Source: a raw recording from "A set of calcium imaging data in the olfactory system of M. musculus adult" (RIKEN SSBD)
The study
In vivo two-photon GCaMP imaging at several levels of the adult mouse olfactory system, comparing activity during nasal airflow (natural breathing, artificial sniffing or continuous flow) and during odors at several dilutions.

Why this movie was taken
It is one recording of many, apparently trial 3 with para-anisaldehyde (1:100, inferred from the file name). The mouse is living and tracheotomized, with artificial sniffing, one cycle per 0.6 s (inferred). GCaMP3 reports calcium in olfactory bulb mitral/tufted cells (dendrites in glomeruli, inferred). Both panels show the same 509 x 509 µm field. Left: gray fluorescence. Right: dF/F against the mean of 48-53 s; black no change, red to yellow to white increase, blue to cyan decrease. Frames are 0.429 s apart, a 3-frame running mean, covering 39.9-77.3 s of an 81 s recording. Odor times were not recorded; onset near 55 s is inferred from sampled trials of this series. There is no motion or bleaching correction. Single sniffs cannot be resolved, and fast flicker or banding may be aliasing. The recording was not chosen for what it shows and may be uneventful.

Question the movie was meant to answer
Does fluorescence in this field change around the inferred odor time, and if so where, in which direction and for how long?

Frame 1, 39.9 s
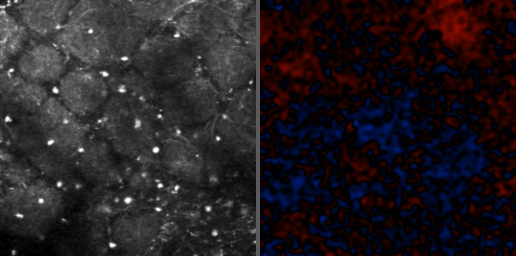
The surface of the mouse olfactory bulb is waiting for odor, with glomeruli only weakly active. Each glomerulus shows as a rounded patch of fine neuropil, roughly 80-100 µm across, bounded by darker seams where juxtaglomerular cells probably sit unlabelled. The patches are presumably apical dendritic tufts of mitral and tufted cells carrying GCaMP3. The compact bright spots could be labelled cell bodies or autofluorescent cells; this frame cannot tell them apart.

From other work, sensory neurons expressing one receptor type converge on each glomerulus and release glutamate onto these tufts, and calcium enters as the tufts depolarize. Local interneurons can suppress the same tufts. Because the mouse is tracheotomized, artificial sniffing draws air through the nose independently of breathing, and airflow alone can drive some sensory neurons. The experiment asks which glomeruli para-anisaldehyde adds to, or subtracts from, that background.

About 15 s before the inferred odor onset, one glomerulus-sized area at the field's edge carries roughly 10% more calcium signal than in the later reference period, while patches in the middle sit slightly below it. This is probably sniff-driven or spontaneous activity in individual tufts; one frame cannot show whether it lasts. Elsewhere the fine mottling is mostly noise, with no odor-like pattern.

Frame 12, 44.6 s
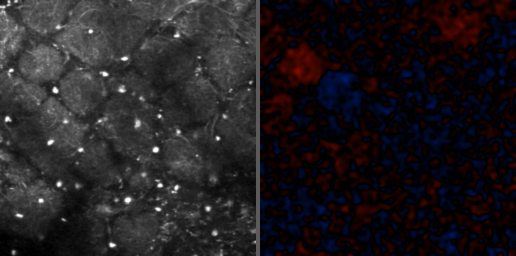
Single glomeruli are changing their calcium independently, about 10 s before the inferred odor onset. One large glomerulus on the left of the field rises as a unit near 40.8 s and is back near reference within about a second. Later the round glomerulus above it strengthens, while its immediate neighbour sits below reference at 44.6 s. The edge glomerulus noted earlier keeps returning above reference.

These signals fill whole glomeruli and stop at their borders, so the tufts within each one are probably driven together by shared sensory input and local dendritic coupling, with little spread to neighbours. That makes tissue movement a weaker explanation. A 0.6 s sniff cycle sampled this slowly should beat at about 1.5 s. The baseline of the lower-left glomerulus follows that beat strongly and the edge glomerulus more weakly, but the flickers of the left and round glomeruli do not, so those are more probably spontaneous bursts. In other work, baseline activity differs between glomeruli and arises from both endogenous and airflow-evoked sensory firing (PMC13116878). The dip need not be inhibition; that glomerulus may simply have been more active during the reference period. A later odor response must outlast or exceed this flicker.

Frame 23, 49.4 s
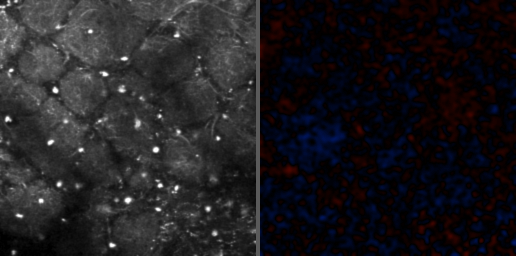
The glomeruli settle toward their reference level, still with no odor-like response about 6 s before the inferred onset. The strongly active glomerulus of 44.6 s has lost most of its extra calcium signal by 45.5 s, while its neighbour is still low; by 46.3 s both are near reference. Their separate recoveries fit brief, independent changes in drive to each tuft better than one glomerulus suppressing the other, though this does not rule out local inhibition.

At 48.5 s a faint rise spans several glomeruli in broad bands, unlike the earlier signals that stopped at glomerular borders, so it probably reflects sniff phase sampled during the scan rather than a spreading response. By 49.4 s the large left glomerulus that rose near 40.8 s sits weakly below reference, perhaps a lull in sniff-driven input.

Part of the calm is built in: from 48 s these frames contribute to the reference average, so slow offsets shrink, and it need not mean the bulb has become less active.

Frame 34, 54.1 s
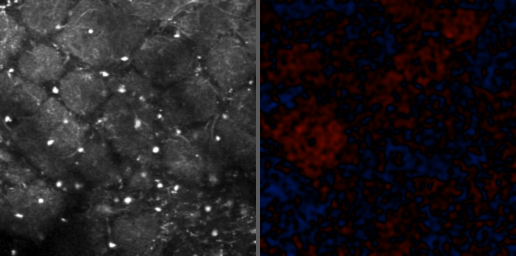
The bulb stays in its baseline state until the last second or so, when the large left glomerulus gains calcium again. Its rise is faint at 53.2 s, reaches 5-6% across the glomerulus by 53.7 s and holds to 54.1 s, so its mitral and tufted dendrites are probably depolarizing together. The upper-edge glomerulus that was active at the start flares even more, to about 8% at 53.7 s, and weaker rises appear in a few glomeruli across the upper right, while areas below and beside them sit slightly under reference.

This could be the earliest odor input, since the 55 s onset is only inferred, but the same left and edge glomeruli rose briefly near 40-42 s without odor. They must persist or grow to count as a response.

Before this, a broad dip across several upper-right glomeruli at 50.2 s is almost gone by 51.1 s, and a small wedge between glomeruli brightens only at 53.2 s. Such brief changes fit uneven or aliased sniff drive and give no evidence of inhibition.

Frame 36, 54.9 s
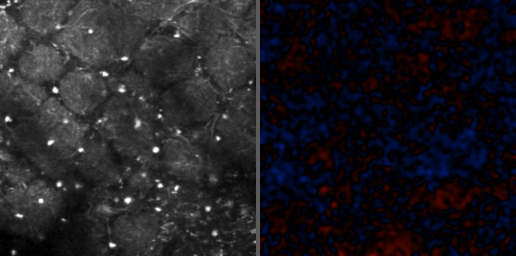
The large left glomerulus loses its extra calcium instead of building on it, so its rise was probably another brief burst of sniff-driven or spontaneous input rather than the start of an odor response. The signal is still strong at 54.5 s, though already patchier on its outer left side, and by 54.9 s only a small lower remnant stays above reference. The whole episode lasted under two seconds, much like the one near 40.8 s, which weakens my suggestion that it was early odor input. The weaker upper-right rises have also faded, though not completely.

Elsewhere, the glomerulus at the bottom of the field and a patch among the bright puncta to its right rise faintly, just as a broader area above them dips. Rise and dip form adjacent bands not confined to single glomeruli, so uneven sniff sampling is a likelier cause than local inhibition. No sustained response has appeared by the inferred onset.

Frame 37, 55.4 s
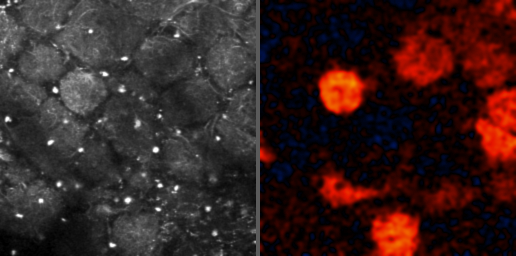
Para-anisaldehyde has probably reached the nose: a selective set of glomeruli gains calcium together in one frame step, far beyond the earlier flicker. The round glomerulus left of centre and the bottom one rise most, with two adjoining glomeruli at the right edge close behind and weaker rises in the upper right. An irregular patch in the lower left also joins. The strongest responders brighten visibly in raw GCaMP3 fluorescence while nearby puncta stay in place, so movement is an unlikely cause.

Most signals fill whole glomeruli and stop at their borders, as expected if sensory axons carrying odor-sensitive receptors excite each shared tuft. The unequal strengths probably reflect differences in receptor sensitivity. The large left glomerulus that flickered earlier stays near reference, so its bursts did not predict odor responsiveness.

The faint bottom rise at 54.9 s, which I attributed to sniff sampling, may instead have been this response's leading edge, blurred by frame averaging. Weak dips between responders remain too small to indicate inhibition.

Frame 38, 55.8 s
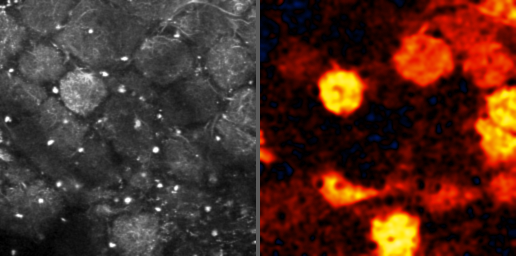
The odor-driven glomeruli keep gaining calcium, so sensory input is probably still adding to their mitral and tufted tufts. The same selective set strengthens: the round glomerulus left of centre and the bottom one still lead, the right-edge pair nearly matches them, and the upper-right glomeruli rise to a middling level. Most tufts brighten throughout up to their borders, and the right-edge pair keeps a dimmer seam between them. The climb combines real input with GCaMP3's rise time and three-frame averaging, so the true onset was probably steeper.

Weaker signal now appears in the glomerulus just above and left of the round responder, perhaps through less sensitive receptors, and diffusely across the lower left and upper right, where out-of-focus processes could contribute. A thin process leaving the top of one upper-right glomerulus also rises, possibly a labelled dendrite carrying the same activity.

The dips between responders shrink, further weakening any case for inhibition there.

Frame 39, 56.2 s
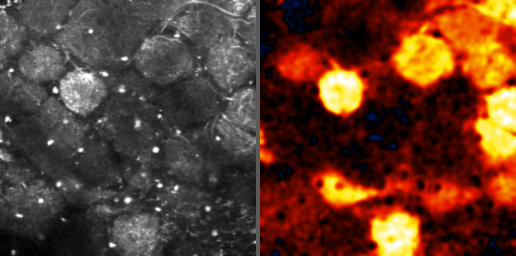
The odor response is still building in every responding glomerulus. The early leaders, the round glomerulus left of centre, the bottom one and the right-edge pair, all climb past a doubling of their fluorescence. The upper-right glomeruli nearly double their gain and the irregular lower-left patch adds about a third, though both stay well below the leaders. Some of the apparent lag of the upper-right group is sampling, because the lower part of the field is scanned up to 0.3 s later within each frame. Their smaller amplitude more probably reflects weaker receptor input.

The glomerulus above and left of the round responder is the one clear latecomer. It now fills to its border, which supports real odor drive there rather than out-of-focus spill; its receptors may be slower or less sensitive, or need odor to build up over successive sniffs. A thin process leaving the top of the round glomerulus also strengthens, probably a labelled dendrite sharing its activity.

Several bright puncta beside the responders stay as dark spots in dF/F. They are more likely autofluorescent or calcium-unresponsive cells than active neurons, though detector saturation could also hide a change. Central glomeruli stay near reference, so the response remains selective, without clear inhibition.

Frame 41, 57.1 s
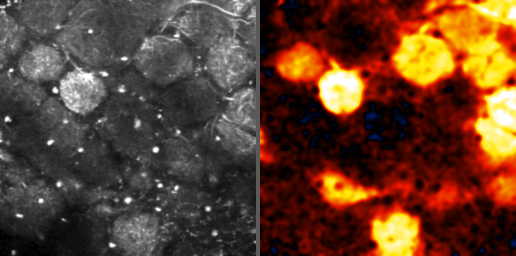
The odor response is splitting into tufts that still gain calcium and tufts that have levelled off. The glomerulus above and left of the round responder climbs most, from weak to moderate in under a second, so it is a genuine late responder, probably with weaker or slower receptor input. The round glomerulus and right-edge pair still edge upward and the upper-right group fills in. The bottom glomerulus, an early leader, slips slightly, and the irregular lower-left patch holds or eases. Receptor adaptation, local inhibition or sniff timing could each end the climb there.

The lower-left glomerulus, which had joined in at about 15%, loses half of that while brighter responders stay high, so its signal was not simply light spilling from them. The same short rise occurs at the same moment in two repeat trials, so this strongly sniff-coupled tuft probably gives only a transient response at odor onset, through fast adaptation or early inhibition.

Small dips below and beside the round responder persist in patches, but the dim glomerulus there averages about zero. Weak suppression by interneurons is possible, yet nothing here exceeds the earlier flicker.

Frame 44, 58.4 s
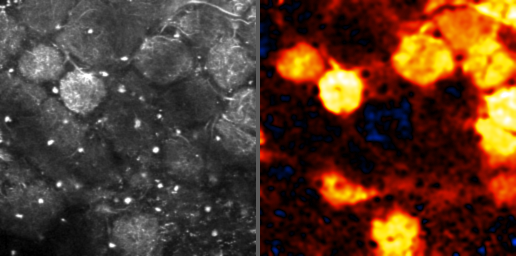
The odor response moves from recruitment to an uneven decline. The bottom glomerulus, among the first to rise, loses most, about a fifth of its gain, while the round leader, the right-edge pair and the large upper-right responder lose about 15-20% and the irregular lower-left patch and neighbouring diffuse signal fade too. The late responder above and left of the round one has slowed its climb but keeps its gain. Odor-driven input probably persists, partly offset by receptor adaptation or presynaptic inhibition.

Two unresponsive places dip. The dim glomerulus below and to the right of the round responder sinks by only about 2%, which earlier flicker also reached, so it is a candidate for suppression rather than a demonstrated case. A glomerulus partly visible at the upper-left edge falls slightly more, by 4-5%. Either could be quieted by interneurons that active neighbours recruit, or by losing sensory input; in other work suppressed mitral and tufted calcium nearly always came with reduced glutamate input (PMC8059884), which favours the second. The steady puncta argue against movement.

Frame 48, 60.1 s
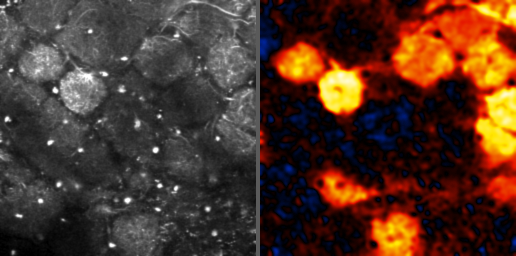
The odor response is fading at different rates in different glomeruli, except in the late responder, which reaches its maximum only now. That tuft peaks near 59.2 s at about 75%, some two seconds after the others, then eases, so its input is slow to build. The bottom glomerulus loses most, nearly a third of its remaining gain, followed by the large upper-right responder. The round leader keeps most of its gain and the right-edge pair stays strong. Unequal decline suggests that adaptation or presynaptic inhibition weakens input more in some glomeruli, rather than odor simply leaving the nose. Habituation to longer odor exposure has been traced largely to the sensory neurons (PMC4585128).

The clearest decrease is now the glomerulus at the upper-left edge, about 11% below reference and beyond any earlier dip there. The dim glomerulus beside the round responder averages 3-4% below. Loss of sensory input or interneuron inhibition could explain both. The near-reference core of the dim one coincides with a steady bright punctum and is not a separate unsuppressed centre.

Weaker dips spread through the neuropil at the left and lower left, and diffuse central signal sinks toward reference; sniff sampling could contribute there.

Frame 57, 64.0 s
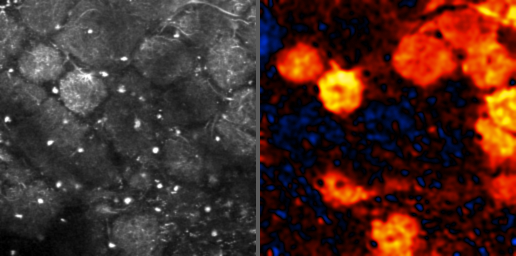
The odor response keeps sinking slowly in all the main responders, about 9 s after onset, with none back at baseline. The round leader, the right-edge pair, the upper-right group and the late responder each lose roughly a quarter to a third of their gain, while the bottom glomerulus, which had already dropped fast, slows to about half that rate. The round leader and right-edge pair remain strongest. Such a gradual, similar decline fits adaptation or presynaptic inhibition during continuing odor, although falling odor concentration cannot be excluded; GCaMP3 decay alone should be faster.

The glomerulus at the upper-left edge deepens to about 16% below reference near 63.5 s and is the best candidate for odor suppression. The dim glomerulus beside the round responder holds a much shallower dip of 2-4%. In two repeat trials the edge glomerulus falls in both, but the dim one in only one, so the second case is weaker. Lost sensory drive or interneuron inhibition could cause either.

The large left glomerulus dips, partly recovers near 63 s and dips again, while the lower-left dips come and go with the sampled sniff rhythm. That suits fluctuating sniff drive better than steady, widespread inhibition, bleaching or drift.

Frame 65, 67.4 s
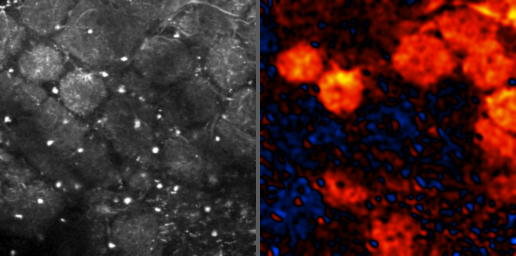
Sensory drive to the responding tufts probably begins to collapse at the end of this interval, perhaps because the odor is ending. From 64.0 to about 66 s the main responders hold or ease slightly, and the bottom glomerulus declines most. By 67.4 s the bottom one falls sharply with the round leader, the right-edge pair and the lower-left patch. This shared step makes odor loss more likely than each glomerulus adapting separately, and suggests the slower decline before it happened with odor still present.

The fall is deepest in the lowest glomeruli and almost absent in the upper-right group and late responder. Because the scan runs down the field, lower lines sample up to 0.3 s later, so much of this order is sampling rather than biology.

The upper-left edge glomerulus stays clearly suppressed until it begins to recover in the last frame, and the dim glomerulus keeps its small dip. A top-edge glomerulus behaves oppositely, creeping to 5-6% above reference while the responders decline. The lower-left glomerulus newly dips at 67.4 s, as the responders fall. It is strongly sniff-coupled, but the same dip follows the collapse in two repeat trials, so it probably reflects reduced activity as odor ends rather than a chance lull.

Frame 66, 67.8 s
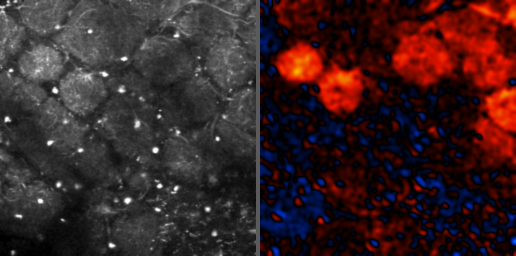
The odor response keeps collapsing across the early responders. The bottom glomerulus and the irregular lower-left patch drop almost to reference in one frame step, and the round leader and right-edge pair fall clearly. The upper-right group eases less. This apparent order, lowest first, largely follows the scan down the field, so the tufts are probably losing sensory drive nearly together, with frame averaging stretching the fall.

The late responder above and left of the round one does not change, so it now outshines that leader. These two neighbours are scanned at nearly the same moment, so line timing cannot explain their difference. The late responder's tuft probably has slower receptor input or calcium clearance, since it also rose late. A glomerulus at the top edge above it meanwhile gains, to about 10% above reference, the reverse of the responders.

The dim glomerulus beside the round responder loses most of its small dip. That would fit interneuron inhibition easing as its active neighbours quiet, but one near-noise step is not proof. The lower-left dip persists, and a weak one appears among the lower-right puncta.

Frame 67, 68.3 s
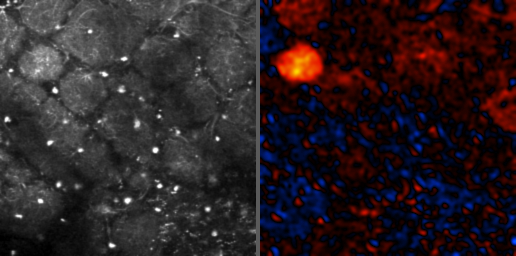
The odor response has now almost ended across the field, except in the late responder, whose tuft holds about 45%, well below its earlier peak but undiminished in this step. The round leader and upper-right glomeruli drop to a faint remnant, the lower member of the right-edge pair returns to about reference, and the upper member keeps only a weak signal. Such a large fall in one averaged step implies an abrupt loss of sensory drive, so odor has probably stopped reaching most of these axons.

Slow calcium clearance alone would not hold the late responder steady. Its tuft probably still receives input, perhaps from receptors sensitive to residual odor, or from an offset response. The upper-right glomeruli lie at similar scan heights, so line timing cannot explain the difference. The glomerulus at the top edge above it keeps rising, to 14%, and is a better candidate for an offset response because it scarcely responded to odor onset. The same rise accompanies the collapse in two repeat trials.

The dim glomerulus beside the round responder is back to about reference, as expected if its weak suppression lifts with the odor.

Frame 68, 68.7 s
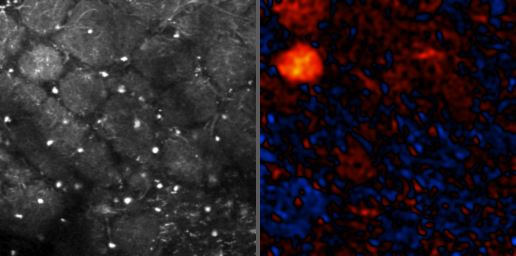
The early odor response is now essentially over: the upper member of the right-edge pair, the last of the early responders with a clear signal, drops to reference or just below within this step. The glomeruli at the upper right edge also sink slightly below reference, while the large upper-right glomerulus keeps only a faint remnant with a brighter thin streak inside it, possibly a labelled dendrite clearing calcium more slowly. The weak undershoot could be lingering inhibition, adaptation or reduced sniff drive, but it is near noise.

The late responder stays strong, so it probably still receives input its neighbours have lost. The top-edge glomerulus above it climbs to about 18% and fills more evenly, which makes an offset response there credible. A small central glomerulus also rises, to 7-8%, just beyond its flicker before odor, and may belong to the same offset group.

The lower-left dip now outlines a whole rounded glomerulus, favouring a loss of activity in one tuft over a general sniff lull. That glomerulus follows the sniff rhythm strongly and had responded only at odor onset, so its sensory neurons may be adapted, or its tuft inhibited, as odor clears.

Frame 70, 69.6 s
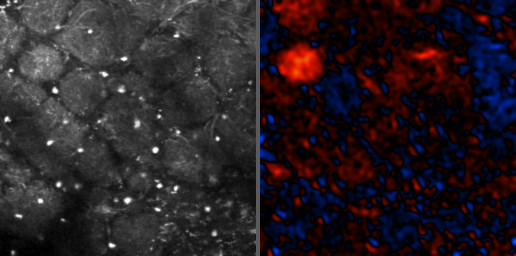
The bulb moves into an after-response phase: some tufts that odor had driven now fall below reference, while the late responder finally begins to lose calcium. The round leader, near reference at 68.7 s, develops a weak dip of about 5% across its whole area by 69.6 s, and the dip along the upper right edge deepens to 8-10% and covers adjoining glomeruli up to their borders. Receptor adaptation or lingering inhibition probably leaves these tufts less responsive to sniff-driven air, though the undershoots must persist.

The late responder stays the strongest but dims, as expected if residual-odor or offset input is fading. The top-edge glomerulus above it keeps most of its rise, and the thin upper-right streak persists.

The dim glomerulus beside the round leader is now about 3% above reference, so release from inhibition or an offset excitation is plausible. The lower-left dip breaks up by 69.6 s, but this strongly sniff-coupled tuft swings with the sampled sniff rhythm, so a brief return to reference does not show that its loss of activity has ended.

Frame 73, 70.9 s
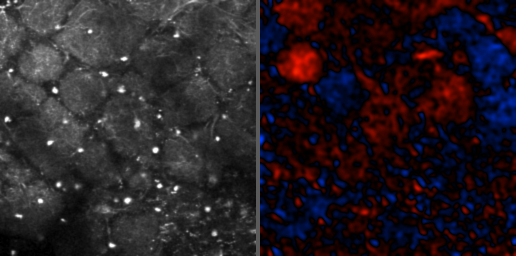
The after-response phase is taking shape: former responders stay below reference, while several tufts that odor had barely driven rise above it. The dip in the round leader grows more even, and the one along the upper right edge holds near 10% and spreads toward the top. The first and last averages share no frames, so these undershoots now pass the persistence test. Receptor adaptation or lingering inhibition probably blunts these tufts' response to sniff-driven air.

The dim glomerulus beside the round leader reaches about 6% across its width by 70.9 s, beyond its flicker before odor. A glomerulus just inside the upper-right dip gains calcium to about 10% at 70.4 s and holds it up to its border. Both rises follow odor end in two repeat trials, so they are offset-linked rather than chance bursts. In the repeat where the dim glomerulus was not suppressed it still rises, which favours offset excitation over simple rebound from inhibition. Offset responses have been reported in a small share of glomerular regions elsewhere (PMC3578271).

The late responder keeps fading, while the top-edge glomerulus slips slowly from its peak. The thin upper-right streak barely decays; slow calcium clearance or continued activity could explain it, since displacement of the tissue is under 1 µm.

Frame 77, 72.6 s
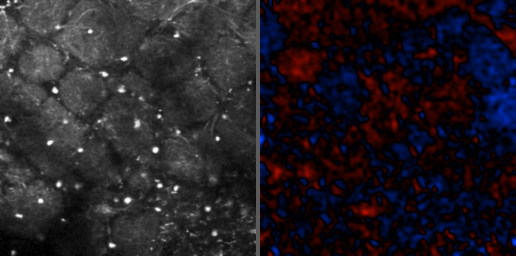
The last odor-related activity is draining away, while the undershoot outlasts it. The late responder keeps losing calcium and by 72.6 s shows only a weak, still glomerulus-wide signal of about 9%, so its residual-odor or offset input is fading. The top-edge glomerulus above it also fades to 7-8%, a broad remnant of its rise at odor end.

The glomeruli along the upper right edge stay 8-12% below reference with little recovery, as lingering adaptation or inhibition would predict. The round leader's dip looks patchier but its average stays 4-6% below reference, so its baseline activity has not clearly returned. Tufts that odor never drove do not sink with them, which argues against general bleaching.

The glomerulus just inside the upper-right dip drops to about half its gain by 71.7 s but then holds 4-5% above reference, and the dim glomerulus also stays raised by about 3%. Both look like long, fluctuating offset activity rather than single bursts. The thin upper-right streak finally fades in place while the tissue stays where it was, making slow calcium clearance or waning activity in that process plausible. A lower-left dip again comes and goes with the sampled sniff rhythm.

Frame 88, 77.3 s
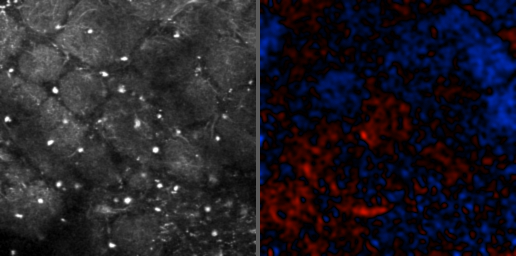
The bulb is back to patchy baseline activity, but the after-response undershoot outlasts the recording. The late responder does not simply fade: its tuft regains calcium from 74.3 s, peaks near 15% at 75.2 s up to its border, and is near reference by 77.3 s. In two repeat trials its tail also carries such bumps but at other moments, so irregular bursts on top of a slow decay are likelier than a fixed phase of odor clearance. The glomerulus just inside the upper-right dip stays 4-8% above reference for most of the interval and returns near reference only at 77.3 s, a sustained offset activity that both repeats share.

The round leader stays 3-7% and the upper right edge up to 14% below reference. Sniff-rate modulation in the upper right-edge glomerulus is also much weaker than before odor, averaged over the repeats, while glomeruli such as the lower-left one keep theirs. This fits lingering adaptation of its sensory input, or inhibition, blunting the response to air.

At 77.3 s the dim glomerulus and the lower-left neuropil rise together. The lower left was dipping at 76.4 s, so its swing is probably sniff sampling; the dim glomerulus has stayed slightly raised for most of the interval.

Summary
In a glomerulus, sensory axons carrying one receptor type excite the shared tufts of mitral and tufted cells, while local interneurons can restrain them (known from other work). Here GCaMP3 probably reports calcium in those tufts.

From 39.9 to 54.9 s, single glomeruli flickered for a second or two. Some, above all the lower-left one, followed the artificial sniff rhythm; others, including the large left one, did not and were probably spontaneously active. At 55.4 s a selective set rose together: the round glomerulus left of centre, the bottom one, the right-edge pair, an irregular lower-left patch and, more weakly, the upper-right group. The lower-left glomerulus joined only briefly. Most peaked at 56-57 s; the late responder above and left of the round one joined from 55.8 s and peaked near 59 s. All then declined, which suggests adaptation or presynaptic inhibition, and at 67.0-68.7 s most collapsed nearly together, probably as odor ended. The late responder held until about 68.7 s and faded by 72.6 s, with a small rise at 74-76 s. After the collapse several former responders stayed below reference to 77.3 s, while a top-edge glomerulus and a few others that odor had barely driven rose.

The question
Yes, fluorescence changes, and the increase is clear. It begins by 55.4 s, close to the inferred onset, fills particular glomeruli up to their borders and lasts about 12-13 s in most, a few seconds longer in the late responder. The frames at 55.4, 60.1 and 68.3 s show its start, persistence and end. Two repeat trials show the same glomeruli, nearly the same amplitudes and main onset times within about 0.2 s, so the response is locked to the stimulus, although no blank trial was available to prove that the odor itself is the cause. Decreases occur as well. During odor, the glomerulus at the upper-left edge falls by up to 16% and also falls in both repeats; the dim glomerulus beside the round leader falls only 2-4%, and in one of the two repeats. After odor, the undershoot reaches about 14% at the right edge and 3-7% in the round leader in this trial and also recurs in the repeats. It is not explained by the tissue shift, which is under 1 µm.

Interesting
1. Some tufts are active mainly as odor ends. The late responder holds its calcium when others collapse (68.3 s). The top-edge glomerulus creeps up from about 65 s and peaks near 18% at 68.7 s; the dim glomerulus, a small central one and one inside the upper-right dip rise afterwards. I am confident of the timing, which repeats in three trials, but not the cause: residual odor, slow receptor input, or an offset response. Offset responses made up about 2% of responding glomerular regions in another study (PMC3578271). Recorded odor concentration, different odor durations and imaging of the sensory axons would separate these.

2. Former responders stay below reference for about 8 s, and the upper right-edge glomerulus also loses much of its sniff-rate modulation, while unresponsive glomeruli keep theirs. Lingering adaptation of sensory neurons, which dominates after longer odor exposure elsewhere (PMC4585128), or inhibition could do this. I am moderately confident of adaptation. Pausing the sniffs would show whether the undershoot is lost airflow drive, and blocking GABA receptors would test inhibition.

3. The suppression during odor is usually ascribed to interneurons, but suppressed mitral and tufted calcium nearly always came with reduced glutamate input in other work (PMC8059884). Nothing here separates the two; imaging glutamate and calcium together in the upper-left edge glomerulus would. My confidence is low because that glomerulus is cut by the field edge.

